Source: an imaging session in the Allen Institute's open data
# The neuron that fired after it was paid

A mouse was offered water for raising the activity of one neuron in its motor cortex. Over 24 minutes its success rate climbed from 39% to 86%, which looks like a neuron being trained. The neuron's own record says something else. It had been busy while the mouse rested, but in the task it was mostly quiet while it controlled the water spout. It fired mainly just after the water arrived, too late to earn anything. The spout was moved mostly by flicker in the light measurement, and a 6% rise in the cell's baseline brightness accounts for most of the improvement.

The session therefore offers only weak evidence of learning. It also shows a few neighbouring cells in upper motor cortex keeping different schedules as the mouse waits, licks and drinks.

## The circuit and the task

Excitatory neurons in layer 2/3 of motor cortex combine input from sensory cortex, thalamus and each other, and pass the result to the deeper layers that send commands to the brainstem and spinal cord. Here they were imaged 125 micrometres below the surface of primary motor cortex in a head-fixed, ten-month-old male mouse. They carried GCaMP6s, a protein that brightens for a second or so after a cell fires. The experimenter outlined 25 presumed cells in a field about 0.8 millimetres across. They were followed about 19 times a second, first through four minutes of rest and then through 95 trials.

One cell, the conditioned neuron, was wired to a motorised spout. Once the cell was quiet, a trial began: the spout drew back and a tone sounded. Whenever the cell's brightness passed a threshold the spout could step closer, and brighter signals made it step faster. Nine steps, about 6 millimetres, within ten seconds made water available at the next lick. The mouse collected 58 rewards. In this version of the task the rig also commanded about two and a half seconds of blue light after every trial. Whether light reached the animal is not recorded.

After four fruitless trials the threshold was lowered, from about 48% to about 23% above the cell's baseline, and it stayed there. Below, "early" means trials 5 to 45 and "late" means the last 50, a split placed where performance jumped. Three early trials with gaps in the imaging are left out. A "burst" is a quarter-second rise of at least 30% or so, more than measurement noise usually produces.

The usual outcome is known from 78 sessions in ten mice (Daie and colleagues, 2026, bioRxiv preprint). The conditioned neuron becomes more active within minutes, more so than most of its neighbours, and its bursts deliver most of the spout's travel in the last second before reward. This cell departed from that pattern.

## 1. The conditioned neuron answered the water

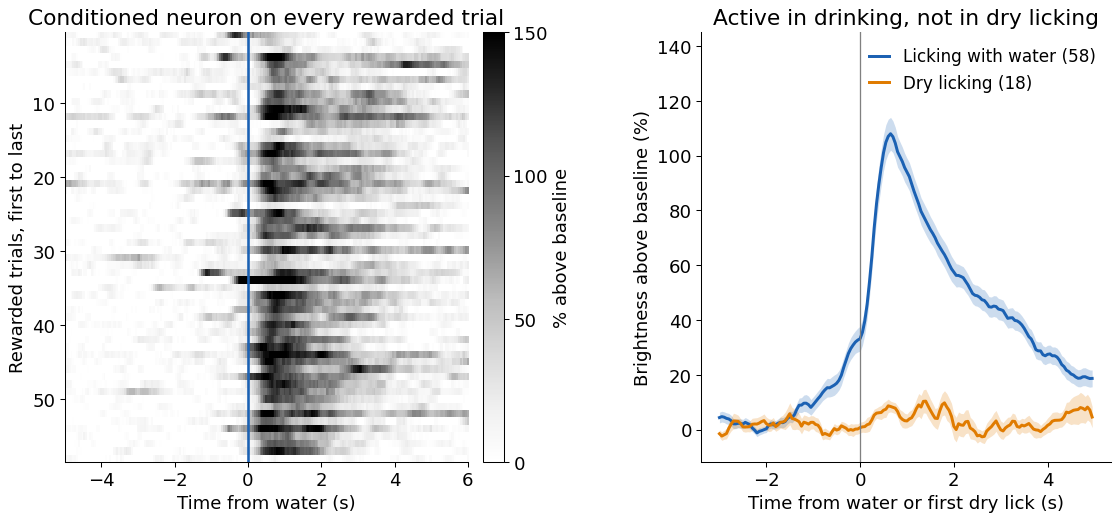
The conditioned neuron stood more than 30% above baseline after 52 of the 58 rewards. Its average response reached half height 0.25 seconds after the water valve opened, peaked at 111% above baseline at about 0.7 seconds, and fell back to half by 2.3 seconds. The five seconds after each reward made up a fifth of the session but held 77% of the cell's burst signal. The periods when it could move the spout made up half the session and held 6%.

This response was not the tail of a burst that had won the trial. It rose afresh after the water, and its size had little to do with the cell's activity just beforehand (rank correlation 0.16). Some rise before the water is guaranteed, since the spout cannot arrive without it.

Dry licking did not drive the cell. In 18 bouts of licking on failed trials, it brightened by 7%, about as much as the surrounding tissue, against 93% in the matching period after water. On 26 successful trials the mouse began licking well ahead of the reward, by a median of almost a second. The cell stood at 12% during those dry licks and 88% once water came. Brain movement is an unlikely cause, because the image shifted less during drinking (0.8 micrometres) than during dry licking (about 1.4).

The likely drive is something that comes with drinking: fluid in the mouth, swallowing, or the switch to fast rhythmic licking. Dry licking began at about four contacts a second and soon petered out, whereas drinking held at seven, so a movement explanation remains open. The link was not automatic, since the mouse licked just as fast after the six rewards that drew little response. A signal of reward itself is also possible, as other work has found reward responses in several cell types of mouse motor cortex (Lee and colleagues, 2022, eLife).

## 2. A cell that was busy at rest went quiet during the wait

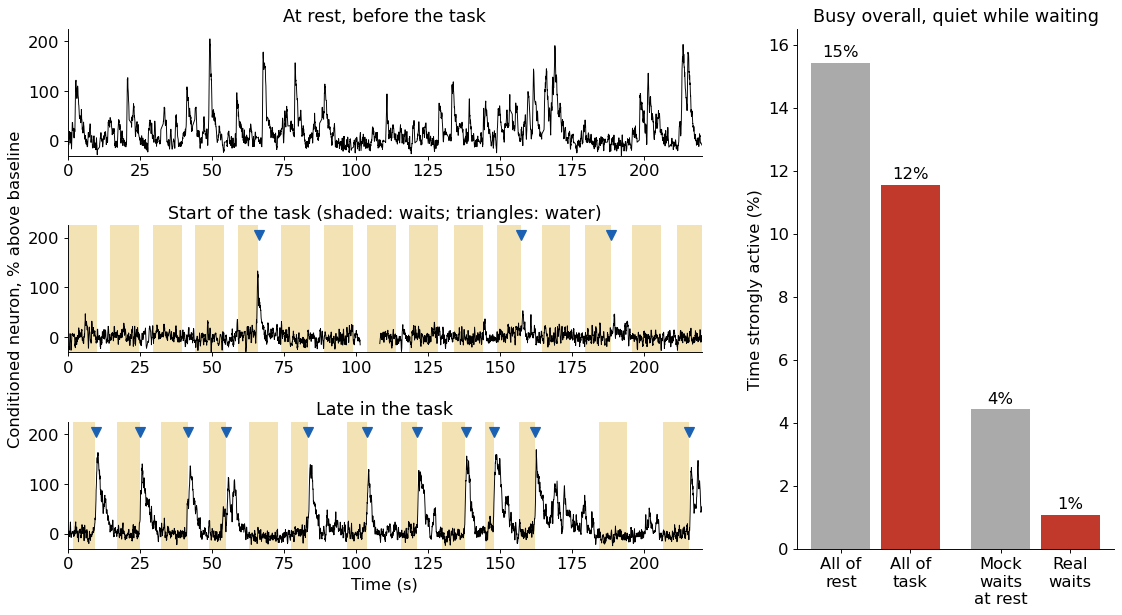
Before the task, the same neuron produced about 12 bursts a minute. It was strongly active, meaning more than 50% above baseline, for 15% of the time. Over the whole task that share was not much lower, at 12%, but the activity was now packed into the seconds after water. While the mouse waited for the spout, the share was 1%.

The rules exaggerate this contrast, because a wait begins only when the cell is quiet and a large burst soon ends it. Cutting the resting activity into mock waits by the same rules gives about 4%, or up to 7% with a laxer rule for starting. The real waits were still several times quieter. The quiet was there from the first trial, half a minute after the rest period ended. It also filled the pauses after failed trials (about 1%), so it was not switched on by each tone.

Had the cell simply carried on as before, the mouse would have done well from the start. Its resting activity, replayed through the rule that moved the spout, succeeds on about 90% of trials in a median of four to five seconds. The real mouse approached that success rate only late in the session, and even then needed 6.6 seconds.

The field as a whole did not clearly quieten. Of the five cells most active at rest, four, including the conditioned neuron, lost at least four fifths of their active time during the waits. But picking out the most active cells exaggerates any later fall, and one of the four had been active only in the first minute of rest. Among all 24 neighbours, 13 fell and 11 rose. The conditioned neuron was strongly active for 9% to 21% of every quarter of the rest period, so one lucky spell does not explain its fall.

A plausible guess is that waiting for water puts the cortex in a different state, with more inhibition onto this cell or less of the input that drove it at rest. Whatever that input was, the resting bursts came with no scheduled reward, so the cell is not purely a water detector.

## 3. Flicker did most of the work

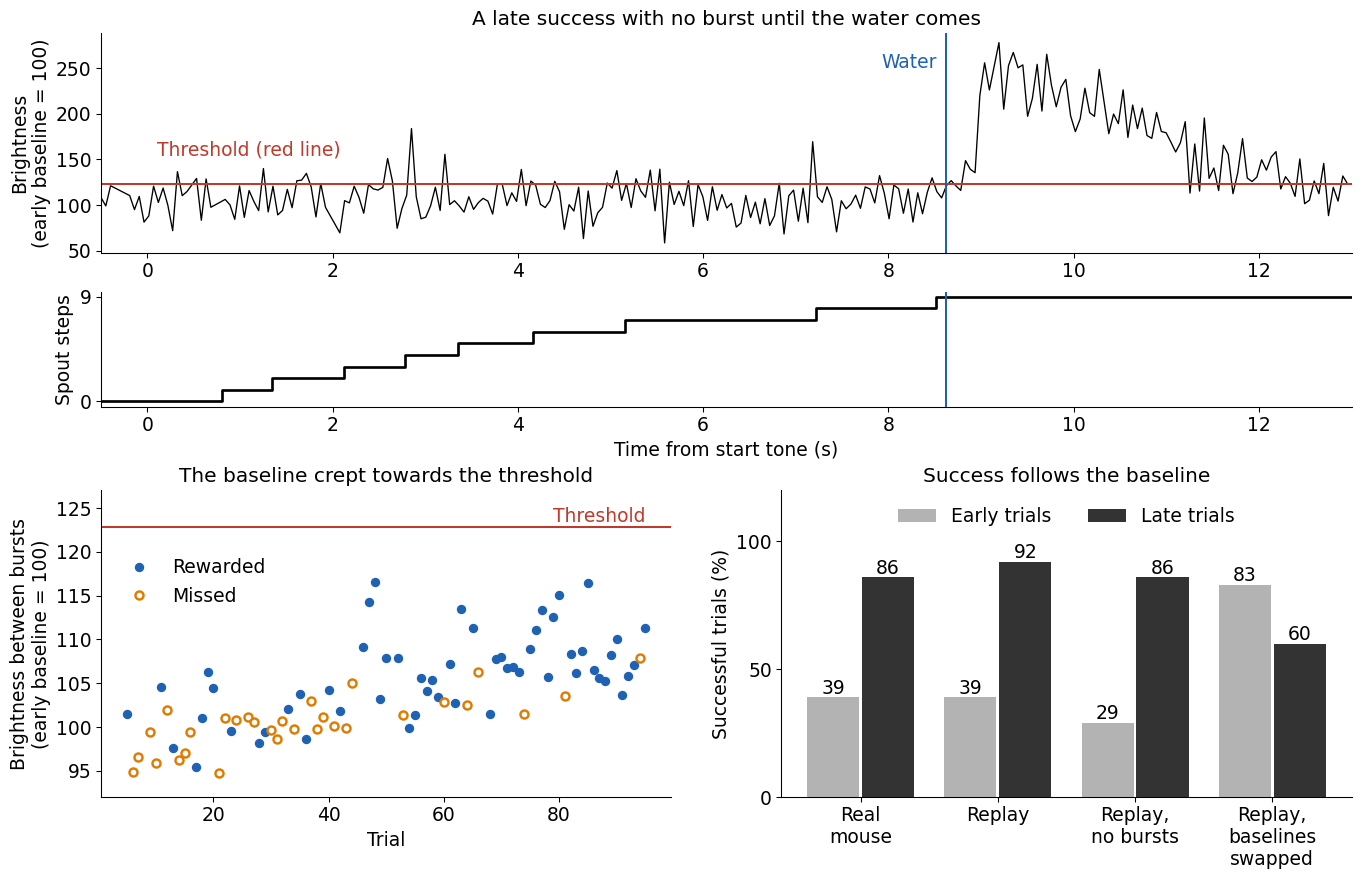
With the neuron so quiet, something else had to move the spout. The brightness of a single cell in a single image is a noisy quantity, here scattering by about 18% of baseline. The threshold sat only 23% above baseline. Even between bursts, 15% of images crossed it, and the spout crept forward at about one step a second. That is almost exactly the pace needed to make nine steps in ten seconds.

Of 727 steps, 84% came outside any burst. Looser or stricter definitions of a burst give 77% to 87%. In about half of the 58 successes the cell produced no burst before the spout arrived, and in only 11 did bursts supply most of the steps. Failures were typically near misses: 22 of 30 stopped one or two steps short.

The flicker has the marks of photon noise. It was almost unrelated from one image to the next (correlation about 0.1), whereas a calcium signal lasts for many images, and its variance grew in step with brightness across the 25 cells. Isolated spikes could be hidden in it.

Real bursts did help when they came. Trials driven mostly by bursts finished in a median of 3.2 seconds, against 8.0 seconds for successes without one. The neuron had control of the spout and seldom used it.

## 4. A small rise in baseline explains most of the improvement

The mouse succeeded on 15 of 38 early trials and 43 of 50 late ones. Between those periods the conditioned neuron's brightness between bursts rose by 6%. So near the threshold, that small change raised the share of images crossing it from 11% to 19%, and the spout's creep from 0.78 to 1.10 steps a second. A spout that had usually just failed to arrive now usually made it.

Replaying the cell's signal through the spout's rule gives 39% success early and 92% late, close to what happened. With every burst cut out, the improvement survives, from 29% to 86%. Adding the 6% to the early signal lifts its success to 83%, and removing it from the late signal drops success to 60%. The baseline thus accounts for roughly 60% to 80% of the gain.

Why the baseline rose is unsettled. It was equally raised just before the tone, so it was not an effort timed to the trial. It was no higher after a reward than after a failure, which argues against calcium left over from the last drink. The other cells drifted by up to 10% in either direction, with a median of 2% up, and a few rose as much as the conditioned neuron. The image also slid by one to two micrometres, so the cause could be optical.

The rise was not smooth, however. Across an imaging gap just before performance jumped, the cell brightened by 7% from one minute to the next, more than any neighbour, while the typical neighbour gained 1%. It then sank partway back and climbed again. A small increase in steady firing fits this record as well as optical drift does.

## 5. The neuron did change, though not clearly by learning

Some evidence favours learning. Bursts during the wait, when they could be useful, rose from 16 early to 27 late in nearly equal time. Large ones, more than 50% above baseline, rose from 4 to 15. Allowing for slow swings in activity, the rise in large bursts is hard to put down to chance (p = 0.02), but the total is less convincing (p = 0.08). Even late, bursts came fewer than five times a minute, well below the rate at rest.

Other evidence goes against it. The cell never acquired a response to the tone. Its activity in the second or so before reward, which grows in typical sessions, barely changed. It averaged 20% above the early baseline on early successes and 22% on late ones, even with the rise in baseline included.

Meanwhile its response after the water grew, from 70% to 101% above baseline (p = 0.016), although the mouse made 11 licks in the first second and a half in both periods. That trend leans on the first three rewards, which drew weak responses, and is unreliable without them (p = 0.12). The response at least did not fade, unlike the reward responses that Lee and colleagues saw in excitatory neurons, though they followed cells across days.

One guess ties these results together. If reward strengthens whatever activity came just before it, then rewards earned by noise teach the circuit little, because no consistent pattern of firing caused them. And once water comes on most trials anyway, there is little pressure to improve.

## 6. Three neighbours marked waiting, reaching and licking

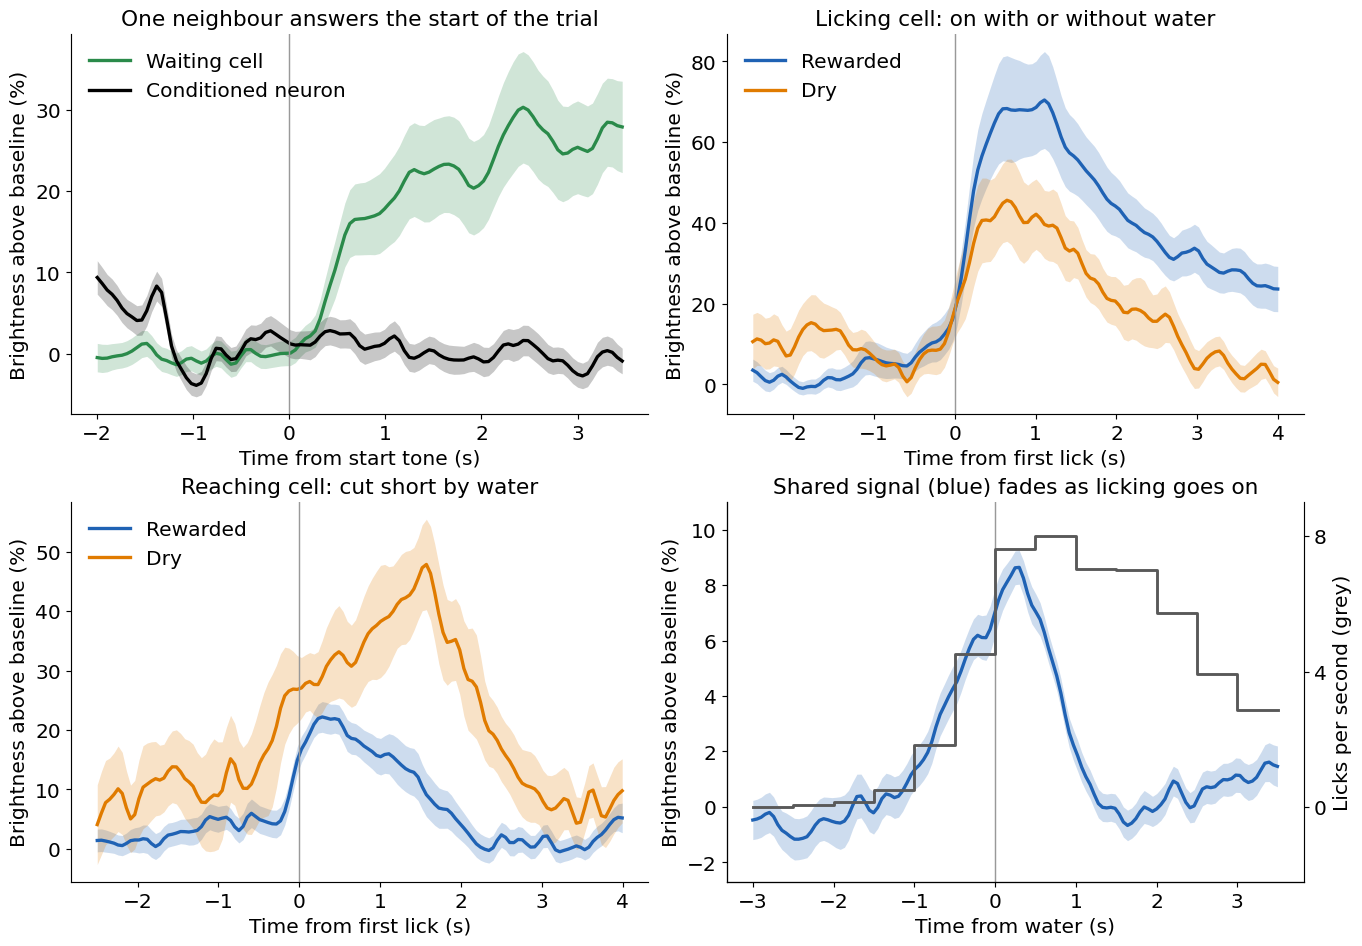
Most of the other 24 cells fired rarely. Three stood out for large, distinct responses.

A waiting cell brightened by an average of 22% in the seconds after the spout withdrew and the tone sounded, through activity on a quarter to a third of trials. No other cell rose by more than a few percent. It was also the one cell that was very active at rest and stayed so during the wait. It had the timing the task required but no link to the spout, and its response did not reliably distinguish successes from failures. The conditioned neuron's dip before the tone, in the same panel, is imposed by the task, which held each trial back until that cell was quiet.

A reaching cell, named for its timing, turned on just before the mouse touched the spout, passing half height about 0.1 seconds before the first contact. It fell away once water came. Around two seconds after the first lick it stood at 4% above baseline on rewarded trials, but at 32% in dry bouts, the reverse of the conditioned neuron's preference. Most dry bouts overlapped the blue-light command, but on 11 failures with the same command and no licking the cell stood at only 8%. It may drive the effort of stretching for a spout not quite in range, or signal that expected water has not come.

A licking cell followed, passing half height about 0.15 seconds after first contact. It needed no water, averaging 41% above baseline in dry bouts and 51% during licks that preceded a reward. It joined in only some of the time, exceeding 30% in 7 of 18 dry bouts and 26 of 58 rewarded ones.

These schedules broadly lasted through the session. Early and late response profiles correlated at about 0.6 to 0.85 for the three cells, and above 0.9 for the conditioned neuron. An ordinary neighbour also scores about 0.7, partly through the shared signal described next, so this is modest evidence of fixed roles. A reasonable guess is that cells keeping such different schedules receive different inputs, established before this session began.

## 7. The tissue brightened for the approach and relaxed during the drink

A weaker signal was shared across the field. The mouse touched the spout before it had fully arrived on 45 of 58 successes, and 15 of the 24 neighbours brightened reliably at the first lick. The typical cell rose by about 8%. Only five clearly exceeded this common rise, so much of it probably comes from the mesh of axons and dendrites around the cell bodies.

The shared signal did not track the amount of licking. Between 1.2 and 2.2 seconds after the water it was back at baseline, while the tongue was still making seven licks a second. Fifteen neighbours dimmed reliably from the moment of reward to this period. The conditioned neuron was the only cell whose overall brightness reliably rose.

This fits the general view that cortex helps start and aim the tongue, while the brainstem sustains the rhythm of drinking. A change of posture at the first lick, or darkening by increased blood flow, could also contribute. Whatever its source, the shared signal appears to have leaked into the task. With the spout one step from home, the conditioned neuron's outline was about 6% brighter even without a burst, so the mouse's own reaching may have helped to trigger the final step.

## What one session can say

These are 25 hand-picked cells in one mouse, and their proportions should not be taken as typical of motor cortex. Their positions were unavailable, so nothing can be said about whether nearer cells were more alike. Spout contacts were the only movements available. The response to water began about two seconds before the blue-light command, but an effect of the light on the pauses between trials, or on learning, cannot be excluded.

Within those limits, the main result is firm. The conditioned neuron was active at rest, mostly quiet while the mouse waited and strongly active while it drank, and 24 minutes of reward barely altered that order.

